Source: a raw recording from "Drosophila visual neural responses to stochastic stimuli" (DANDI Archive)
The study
The authors image neurons of the motion-detection circuit in the optic lobe of living fruit flies during visual stimulation. They alter ion channel expression in single cell types to ask how the timing of excitatory and inhibitory inputs sets the speed tuning of motion detection. Direction-selective T4 cells (light edges) receive excitation from Mi1 and Tm3 and inhibition from Mi4 and CT1.

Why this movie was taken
It is one recording of many, collected to measure how individual cell types respond. This is a female control fly with no manipulation listed (Mi1_GC6f); other flies in the set have para RNAi or slowpoke overexpression in Mi1. The single grey panel is two-photon fluorescence (930 nm excitation) of GCaMP6f in Mi1 neurons, brighter when calcium rises. The clip is a 59.69 s excerpt (raw frames 2845-3624 of 10105), four raw frames averaged per movie frame, about 0.31 s apart, using the stated 13 Hz rate (the series header says 3 Hz, taken to be an error). What was shown during the clip is not stored. Horizontal stripes or uniform flicker are probably stray stimulus light. The stored frames appear already motion-corrected, so black margins or jumps may occur; bleaching was not corrected. Contrast is fixed; scale and orientation are unknown. The clip was not chosen for its content and may be uneventful.

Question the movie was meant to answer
How does calcium in Mi1 neurons of a control fly change over time during a visual stimulus session?

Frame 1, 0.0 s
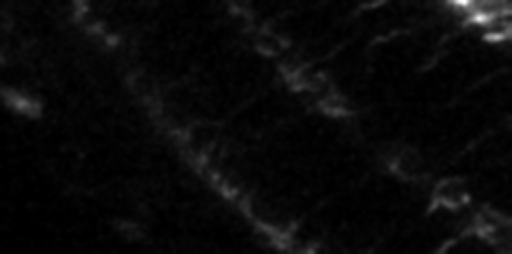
Mi1 neurons are columnar cells of the medulla, one per column, so together they tile visual space. From other work, each sends a neurite down from a cell body in the outer cortex and arborises mainly in layers M1, M5 and M9/10. L1, which carries the light-increment pathway, is Mi1's main input. Brightening lowers glutamate at Mi1's dendrites, relieving inhibition through the chloride channel GluClα, and GABAergic inhibition through Rdl also shapes the response (PMC6845231). Mi1 then depolarises, calcium enters and its probably cholinergic M10 terminals excite T4 dendrites (PMC5435463).

Here the Mi1 population shows this layered plan: two roughly parallel bands of beaded arbors, with thin neurites crossing between them and continuing toward a much brighter corner. The bands are probably M5 and M9/10, with the M10 output terminals in the band farther from that corner. The bright corner would then hold M1 arbors or cell bodies. The faint patches beyond the deeper band I cannot assign.

The recording asks how calcium in these arbors follows the stimulus when Mi1's sodium and potassium channels are unmanipulated. GCaMP6f is dim but patchy in both bands, consistent with low to moderate calcium. One frame cannot separate activity from indicator level or how much membrane lies in the focal plane, so the bright corner need not be the most active part.

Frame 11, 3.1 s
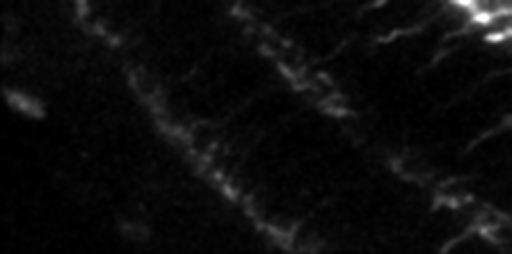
Mi1 calcium probably begins to rise together across many columns at the end of this interval. Until 2.5 s GCaMP6f only flickers, but by 3.1 s it is modestly brighter along much of both arbor bands, in several connecting neurites and in the bright corner. The dark tissue between the bands and the unassigned patch beyond the deeper band brighten little, which argues against stray light or a general gain in signal. A small focal shift remains possible, because individual neurites come and go between frames, and this rise rests on one time point.

A rise in all compartments within about 0.6 s fits depolarisation spreading along each cell and opening voltage-gated calcium channels, as expected if a light increment released Mi1 from L1's glutamatergic inhibition. A shared rise across columns would suggest a wide stimulus, but what was shown is not stored. If the deeper band is M10, its terminals would now be releasing more transmitter onto T4.

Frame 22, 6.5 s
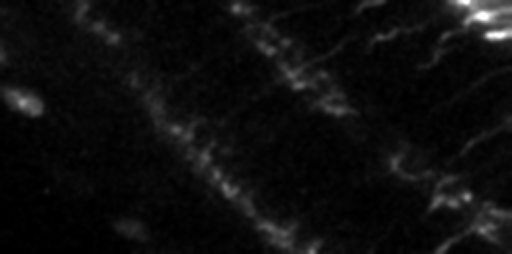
Mi1 calcium stays raised across columns for these 3.4 s, so the rise at 3.1 s was the start of a sustained response. After a brief dip at 3.7 s, GCaMP6f reaches its full level by about 4.3 s, roughly half above the earlier level in both arbor bands and more in the corner and several neurites. It then fluctuates there with no decay and no wave from column to column. GCaMP6f would lose much of this signal within a second or so if entry had stopped, so Mi1 is still being driven and its excitation of T4 probably stays raised.

In other work, a 5 s light flash gives Mi1 a calcium peak that sags to a plateau within 2 s (PMC6845231). No such peak appears here. The dark tissue also starts to flicker from frame to frame, several times more than before 3 s and together across wide stretches of the same scan lines, as stray stimulus light would. The stimulus is therefore probably changing quickly, through flicker or a moving pattern, rather than simply stepping to bright.

The patches beyond the deeper band also brighten, the larger one more slowly than the arbors. Slight movement through the thin focal plane still adds local change: one neurite near the bright corner breaks into pieces at 4.9 s and is continuous again by 6.5 s.

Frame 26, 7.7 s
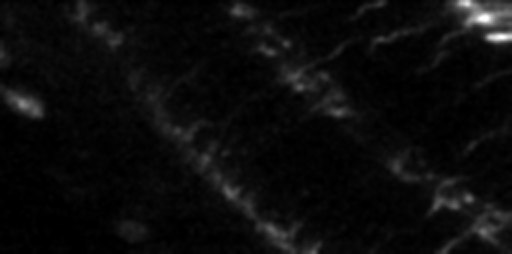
Mi1 calcium stays raised until about 7.4 s and begins to fall together across columns at 7.7 s. GCaMP6f fluctuates near its plateau at 6.8-7.4 s, then by 7.7 s has lost roughly 40% of its rise in both arbor bands and one neurite, and less in the bright corner. The drive to Mi1 is probably ending: less calcium would enter, the indicator would decay and T4 would receive less excitation. This start of a fall rests on one time point.

Tissue movement through the focal plane explains some local changes. The larger unassigned patch beyond the deeper band becomes narrower, and a thin neurite near the bright corner loses its inner stretch by 7.7 s, while the neurite joining the shallower band stays clear. A shared fall in calcium should not keep one process sharp while shortening another. The arbors keep their layered arrangement, so a large shift is unlikely.

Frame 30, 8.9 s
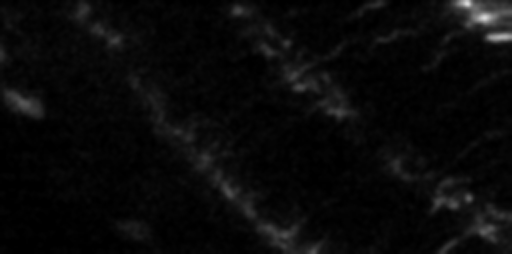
Mi1 calcium falls across the population early in these 1.2 s, so the dimming that began at 7.7 s persists. GCaMP6f drops in both arbor bands, in the connecting neurites and in the bright corner, reaching the level seen before 3 s by about 8.3 s and staying there through 8.9 s. The arbors mostly keep their shape and position as they fade, so the change is mainly calcium rather than focal drift, although one thin neurite still shows different stretches from frame to frame.

A quick shared fall fits GCaMP6f decay after calcium entry drops. The raised period lasted about 5 s. The flicker of stray light in the dark tissue also dies away at about this time, so the calcium probably falls because a fast-changing stimulus has ended and no longer depolarises Mi1. T4 would then receive less Mi1 excitation.

The unassigned patches beyond the deeper band also brightened and now dim with the arbors. They may contain responding labelled cells, though a small axial shift could explain part of their change.

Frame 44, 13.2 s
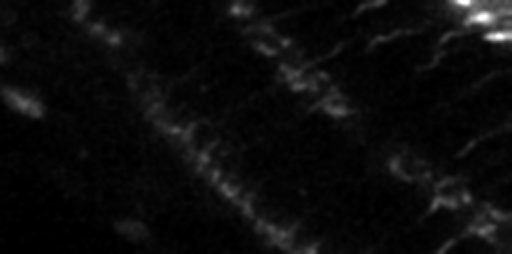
Mi1 calcium stays low for about 4 s and then rises together across columns. From 8.9 to 12.6 s GCaMP6f only flickers slightly in the arbors. It brightens at 12.9 s and further at 13.2 s in the bright corner, along several neurites at once and in both arbor bands. The neurites mostly keep their courses, and the rise spans two successive time points, so drift or a general gain in signal is unlikely. The larger patch beyond the deeper band again changes less at first, as it did at 3.1 s.

Rises near 3 and 13 s, with a fall near 8 s, suggest a stimulus alternating between two states of about 5 s each. Stray light in the dark tissue is steady while calcium is low and begins to vary again at about the time of the rise, so the active state is probably a fast-changing pattern and the other a steady background. Each brightening within that pattern would relieve Mi1 of inhibition in many columns and raise its excitation of T4. A shared fall near 18 s would support this.

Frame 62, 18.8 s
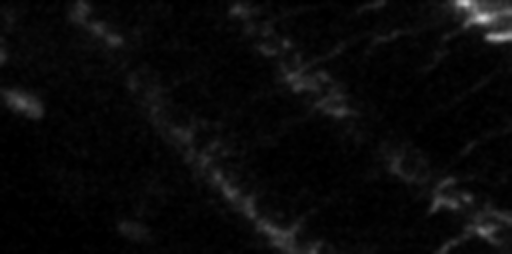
Mi1 calcium stays raised for about 4 s and then falls together across columns. GCaMP6f keeps its higher level in both arbor bands through 17.2 s, slips at 17.5-17.8 s and returns to its low level by 18.8 s in both bands, the connecting neurites and the bright corner, while the arbors keep their places. The fall I predicted near 18 s therefore arrives. Stray light in the dark tissue varies from frame to frame through the raised period and settles as calcium falls, supporting alternation between a fast-changing stimulus and a steady background. When the changing stimulus ends, Mi1 would lose its repeated depolarisation, calcium entry would drop and its excitation of T4 would fall.

The raised level is a plateau rather than a brief spike, so mean calcium entry stays high throughout the active period. Brief shape changes around 16.0 s, when one neurite breaks and another brightens sharply, look like tissue movement. The larger patch beyond the deeper band climbs more gradually than the arbors but also dims by 18.8 s, as at 8.9 s, so it may hold responding labelled cells.

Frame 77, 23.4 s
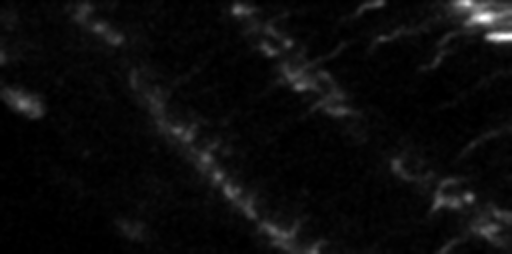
Mi1 calcium stays low for about 4 s and then rises together across columns between 22.8 and 23.4 s. GCaMP6f brightens in both arbor bands, in several neurites and in the bright process at the corner, while these structures keep their courses, so focal drift is unlikely to be the main cause.

Rises near 3, 13 and 23 s, with falls between them, now make a repeating cycle of about 10 s the best reading. A timed visual stimulus probably drives it, active for about 5 s and then steady for about 5 s. The deeper band's swellings and the stretches between them brighten by about the same proportion, so the calcium signal is not confined to the terminal swellings. If that band is M10, Mi1's excitation of T4 would rise again.

The larger patch beyond that band also brightens, having dimmed at earlier falls, while the dark tissue hardly changes on average. It may therefore contain responding labelled cells.

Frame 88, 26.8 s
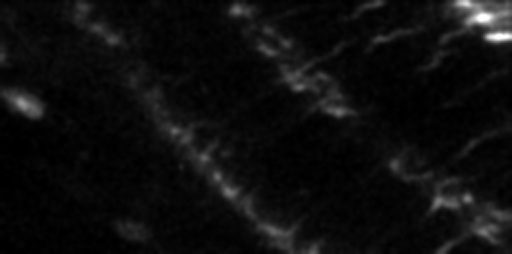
Mi1 calcium rises a little further and then stays raised for the rest of these 3.4 s. GCaMP6f reaches its plateau by about 24.3 s in both arbor bands, the bright corner and several neurites and shows no shared fall through 26.8 s. The deeper band dips briefly near 25.5 s but recovers, so its terminals show no decay from an early peak. The larger patch beyond it keeps climbing slowly after the arbors have levelled off. A faint neurite between the bright corner and the shallower band shows different stretches from frame to frame, probably through slight movement.

In other work a 5 s light flash gives Mi1 a calcium peak that sags to a lower plateau within 2 s (PMC6845231). The absence of that peak here fits continuing drive from flickering or stochastic light, with stray light varying from frame to frame as before. Such drive could keep mean calcium high if calcium entry grows more on depolarisation than it shrinks on hyperpolarisation. Averaged frames 0.31 s apart would blur the fast fluctuations. The roughly 10 s cycle predicts a shared fall near 28 s.

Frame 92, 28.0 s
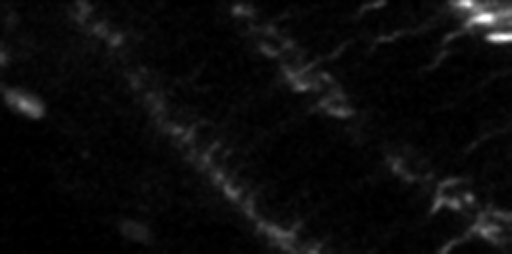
Mi1 calcium begins to fall together across columns at the end of this interval, when the roughly 10 s cycle predicts it. GCaMP6f changes little through 27.7 s, then by 28.0 s has lost about half of its rise along both arbor bands and in several neurites near the bright corner. The arbors keep their places, so a large focal shift is unlikely. The brightest processes in the corner lose less, roughly a third, perhaps because they are slower to clear calcium or were near the display's upper limit.

The end of the stimulus's active period would do this: Mi1 would lose its depolarising drive, less calcium would enter, and the indicator would decay over the next second, with less excitation reaching T4. The smaller patch beyond the deeper band falls with the arbors, while the larger one has lost less so far. The fall rests on one time point, and a low level lasting to about 33 s would confirm it.

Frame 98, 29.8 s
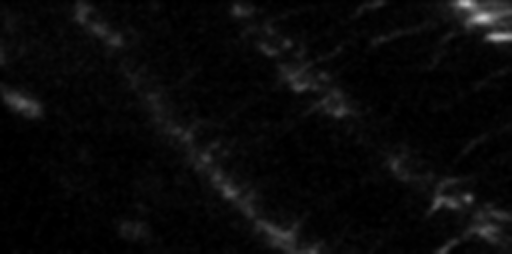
Mi1 calcium completes its fall across columns, so the drop that rested on one time point at 28.0 s now persists, as the roughly 10 s cycle predicts. GCaMP6f loses the rest of its rise in both arbor bands and the thin neurites by about 28.9 s, while the brightest corner processes lose signal stepwise from 28.3 s and reach their low level only by 29.8 s. These structures keep their places, so the main cause is reduced calcium entry after Mi1 lost its depolarising drive, leaving T4 with less Mi1 excitation.

The corner's decline takes over a second, longer than in the fine arbors. Thick neurites or cell bodies, with little membrane for their volume, might clear calcium more slowly. Near the display limit, an earlier fall there could have been partly hidden. The larger patch beyond the deeper band falls at a similar slow pace, as a cell body might, though a slight axial shift may contribute.

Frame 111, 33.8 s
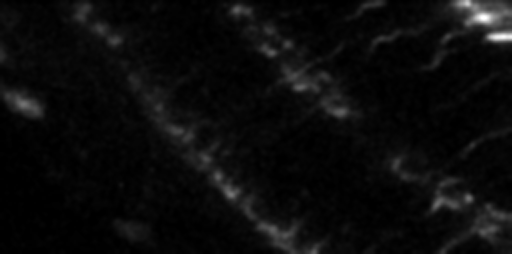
Mi1 calcium stays low until about 32.6 s, confirming the fall at 28 s, and then rises together across columns. GCaMP6f brightens from 32.9 s in both arbor bands, several neurites and the bright corner alike, pauses until 33.5 s and is clearly higher in all of them by 33.8 s. The rise spans several time points, and separate neurites brighten along their existing courses while the dark tissue barely changes, so neither focal drift nor a general gain explains it well. Both deep patches brighten too, to about half of their usual range.

A fourth rise about 10 s after the third makes a timed external stimulus much likelier than spontaneous activity. A fast-changing epoch would repeatedly depolarise many Mi1 cells and raise their excitation of T4. The corner starts with the arbors and neurites, so any slowness there probably concerns calcium clearance rather than entry. The neurites' larger proportional change may reflect their low resting signal, rather than greater calcium entry than in the terminals.

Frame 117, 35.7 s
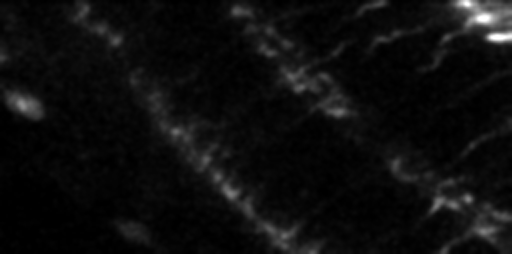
Mi1 calcium goes on rising across columns over these 1.9 s. GCaMP6f reaches its usual high level in both arbor bands and the neurites by 34.2-34.5 s, with the bright corner following by about 34.8 s, and is a little higher still by 35.4-35.7 s, with no early decay. The full climb therefore takes about 2 s from its start near 32.9 s, slower than the earlier rises, which mostly took about a second. Entry would still exceed clearance until the signal levels off. GCaMP6f would lose much of its signal over this time if entry had stopped, so Mi1 is still being driven, probably by light fluctuations too fast to resolve here, and probably keeps its excitation of T4 raised.

The slower rise could mean that the stimulus in this epoch begins weakly or differs in content, as a stochastic one would, but the stimulus was not recorded. The neurites entering the shallower band lengthen unevenly and without a front moving along them, so small tissue movement contributes. The larger patch beyond the deeper band also climbs and looks rounder by 35.7 s. The cycle predicts the next shared fall near 38 s.

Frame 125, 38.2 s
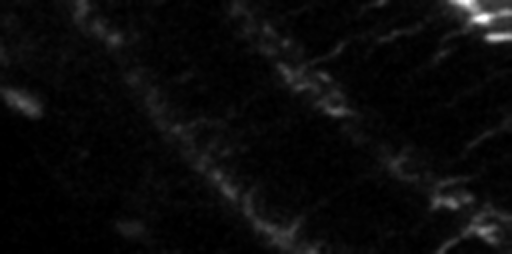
Mi1 calcium peaks near 36 s, sags from about 36.9 s and then begins its next shared fall, near the predicted 38 s. GCaMP6f slips in both arbor bands at 36.9 s, holds somewhat lower through 37.5 s, then by 38.2 s drops close to its low level in much of both bands and in the neurites nearest the shallower band. Loss of depolarising drive would do this: calcium entry falls, the indicator decays and T4 receives less Mi1 excitation. The thick corner processes start to dim with the arbors but have farther to go, so slower clearance there remains possible.

The deeper band sags a little more than most other compartments before the drop, which it did not do before the 28 s fall. Calcium in its terminals may sag during sustained drive, through calcium-channel inactivation or adapting input, but a weaker stimulus late in this epoch or axial drift would also explain it.

Movement contributes at 38.2 s: one corner neurite breaks up while a neighbouring process becomes clearer. The deep patches dim with the arbors. The fall needs to persist to be secure.

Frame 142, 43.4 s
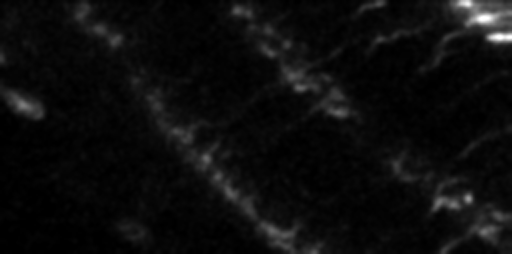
Mi1 calcium stays low for about 4 s, which secures the 38.2 s fall, and then rises together across columns between 42.5 and 43.4 s. GCaMP6f brightens in the thick corner processes, several neurites and both arbor bands. These keep their courses while the dark tissue hardly changes, so calcium entry explains the rise better than drift. The climb takes under a second, faster than the one that began near 32.9 s.

This fifth rise, again about 10 s after the last, fits a timed stimulus depolarising many Mi1 cells and renewing their excitation of T4. The deeper band recovers fully from the sag I saw before the last fall, so whatever reduced calcium there did not last.

The thick corner process fades further until about 40.6 s, so slower clearance there remains possible. The smaller deep patch briefly shows a brighter rim around a darker centre. A cell body whose nucleus excludes GCaMP6f would look like this, but in so dim a structure the rim could be noise.

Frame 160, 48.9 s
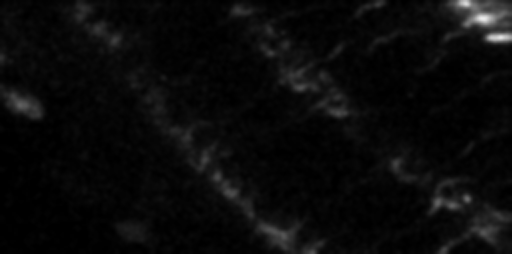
Mi1 calcium stays raised until about 47.7 s and then falls together across columns, as the roughly 10 s cycle predicts. GCaMP6f begins to dim at 48.0 s in both bands and the neurites, has lost more than half of its rise there by 48.3 s and is nearly back to its low level by 48.9 s, with the thick corner processes trailing by several tenths of a second. Most structures keep their courses, so loss of depolarising drive, with less calcium entry and weaker excitation of T4, explains this better than drift. The corner's lag repeats what followed the 28 s fall and supports slower calcium clearance in thick processes.

Most of the deeper band holds its level through 47.4 s, so this cycle gives little support to my idea that terminal calcium sags well before the drive ends.

The larger deep patch keeps brightening until about 47 s and then dims with the arbors, so it may contain responding labelled cells. The smaller patch does the same, and its rim is gone by 44.3 s, which leaves the rim as weak evidence for a cell body. A sustained low level until about 53 s would secure this fall.

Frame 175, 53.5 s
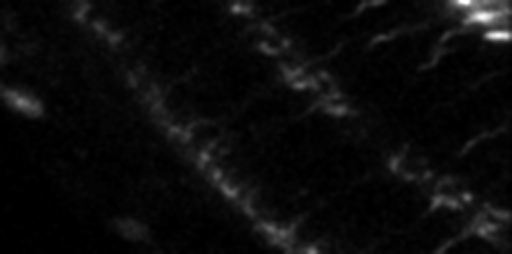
Mi1 calcium stays low until about 52.6 s, securing the 48.9 s fall, and then rises together across columns by 53.5 s. GCaMP6f fades a little further in the neurites and thick corner processes, reaching its lowest level around 51-52.5 s. At 52.9 s both arbor bands, the neurites and the corner are already up by about a third of their usual rise, and by 53.5 s by more than half in most places. No compartment clearly leads, as expected if depolarisation spreads along each cell much faster than the 0.31 s between frames.

This sixth rise, again about 10 s after the last, fits a timed stimulus that repeatedly depolarises many Mi1 cells and renews their excitation of T4. One neurite between the brighter ones stays faint and broken, probably because it lies partly out of focus. The smaller deep patch fades and returns with the arbors, so it too may hold responding labelled cells, though slight axial movement remains possible.

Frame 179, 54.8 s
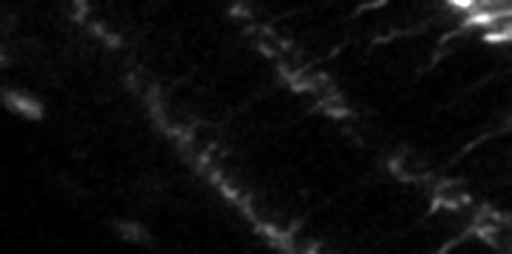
Mi1 calcium completes its rise at the start of these 1.3 s and then holds. GCaMP6f climbs further between 53.5 and 53.8 s in both arbor bands, most neurites and the bright corner, and stays near that level through 54.8 s. As in most earlier high periods, the rise levels off about a second after it begins, and calcium entry then roughly matches clearance. Mi1 is therefore still being driven and probably still exciting T4 more strongly.

The remaining changes differ between neighbours, which points to slight tissue movement. By 54.8 s one neurite near the corner fades and breaks along its inner stretch, while the next bright one lengthens toward the shallower band and the corner processes change shape. The deeper band holds its level, so there is no sign here of sagging terminal calcium. The cycle predicts a shared fall near 58 s.

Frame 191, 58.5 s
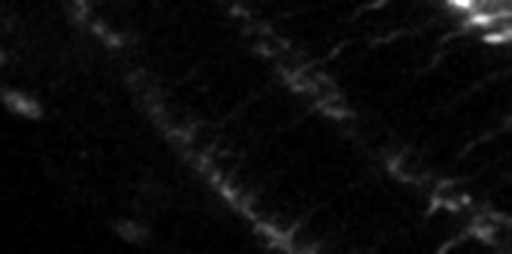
Mi1 calcium stays raised until about 57.8 s and then falls together across columns by 58.5 s, when the roughly 10 s cycle predicts it. GCaMP6f drops at 58.2 s and again at 58.5 s in both arbor bands, in several separate neurites and in the thick corner processes, all of which keep their courses, so loss of depolarising drive explains this better than focal drift. As calcium entry drops, Mi1 would release less transmitter and T4 would lose part of its excitation.

The deeper band is as bright at 57.5-57.8 s as at any time in this period and fades with the other compartments, so sagging terminal calcium is not a consistent feature of these high periods. Both deep patches fall with the arbors, the larger one to near its low level, as they would if they held responding cells. Some corner processes and one neurite grow unusually bright from about 56 s, probably through a slight focal change.

The timing of this sixth fall fits the earlier ones. Mi1 in this control fly therefore alternates between about 5 s of higher and 5 s of lower calcium, most likely following a timed stimulus. Stray light fluctuates from frame to frame during the high periods and is steadier between them, so fast-changing light is likelier than steady brightness.

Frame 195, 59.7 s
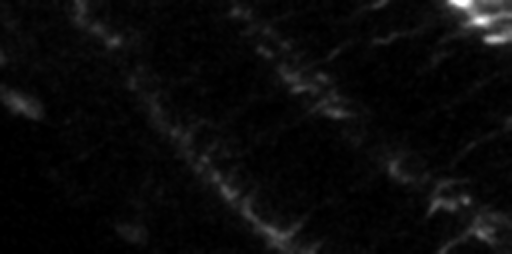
Mi1 calcium keeps falling across columns, so the drop that began by 58.5 s persists. GCaMP6f fades further in the deeper arbor band, most clearly by 59.4 s, and more modestly in the shallower band and several neurites, with no shared recovery by 59.7 s. With depolarising drive gone, calcium clearance would outpace entry, and T4 would receive less Mi1 excitation.

The thick corner processes do not change together: one dims by 59.7 s while its neighbour stays bright and becomes more compact. Slight tissue movement would explain the difference between them, and the softer outline of the larger deep patch suggests it too. Slower calcium clearance probably adds to it, because the corner also trailed the arbors after earlier falls.

All six falls, about 10 s apart, are now followed by lower signal at more than one time point. This supports repeated, population-wide Mi1 responses to a timed stimulus, though its form and the effect on T4 were not recorded.

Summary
Mi1 neurons link the light-increment pathway to T4, with one cell per medulla column. From other work, brightening relieves Mi1 of glutamatergic inhibition and GABA also shapes the response (PMC6845231); Mi1 depolarises, calcium enters, and its terminals excite T4.

Here GCaMP6f reports calcium in two arbor bands, probably M5 and M9/10, in connecting neurites and in bright processes nearer the likely outer medulla. These compartments rise together near 3, 13, 23, 33, 43 and 53 s, and fall near 8, 18, 28, 38, 48 and 58.5 s. Each level lasts about 5 s. On average the arbors gain about 45-50% in signal, and the corner and brighter neurites about 75-120%. The thick corner processes trail the arbors as signal falls.

The regular timing across columns suggests a timed stimulus that repeatedly raises calcium entry, followed by clearance when drive ends. Stray light in the dark tissue fluctuates several times more from frame to frame during the high periods, so the stimulus is probably fast-changing light alternating with a steady background. Mi1's excitation of T4 probably rises and falls with it, but T4 was not recorded. Slight tissue movement explains much of the uneven change between neighbouring neurites.

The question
The movie answers this largely. Mi1 calcium alternates between higher and lower levels with a period of about 10.1 s, and almost every labelled site changes in step within one 0.31 s frame. The low level does not drift over the minute and the six high levels are similar, so neither bleaching nor growing adaptation is evident. Two other control flies of the study show a cycle of about 10 s; a third does not, so the pattern probably depends on what was shown.

Without a stimulus record, I cannot tell full-field flicker from a moving or stochastic pattern, or confirm that light drove the cycle. The times assume the 13 Hz rate. Any effect of Mi1's ion channels needs comparison with manipulated flies under the same stimulus.

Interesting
1. Mi1 calcium holds a plateau for about 5 s without an early peak, although in other work a 5 s flash gives a peak that sags to a plateau within 2 s (PMC6845231, PMC13211874). Fast-changing light could sustain mean calcium, and the stray-light flicker supports it. The plateau is secure, its cause fairly likely. Test: align raw frames to stimulus records, and compare steady with flickering light using voltage and calcium indicators.

2. Thin neurites brighten in step with the arbors and proportionally more, so depolarisation may open calcium channels along the whole cell, perhaps aided by para. The shared rise is secure; para's role is a guess, and a low resting signal could exaggerate the neurites' change. Test: compare neurite-to-terminal response ratios in control and para RNAi flies, with a calcium-insensitive marker to correct for movement.

3. Both patches beyond the deeper band brighten and dim with every cycle, by about 55-65%, sometimes rising more slowly than the arbors. They may be responding labelled cell bodies of another type: C2 cell bodies, for example, lie between medulla and lobula plate (PMC13211874). That they respond is fairly secure, their identity is not. Test: take a volume stack with membrane and nuclear markers, and record at several depths.

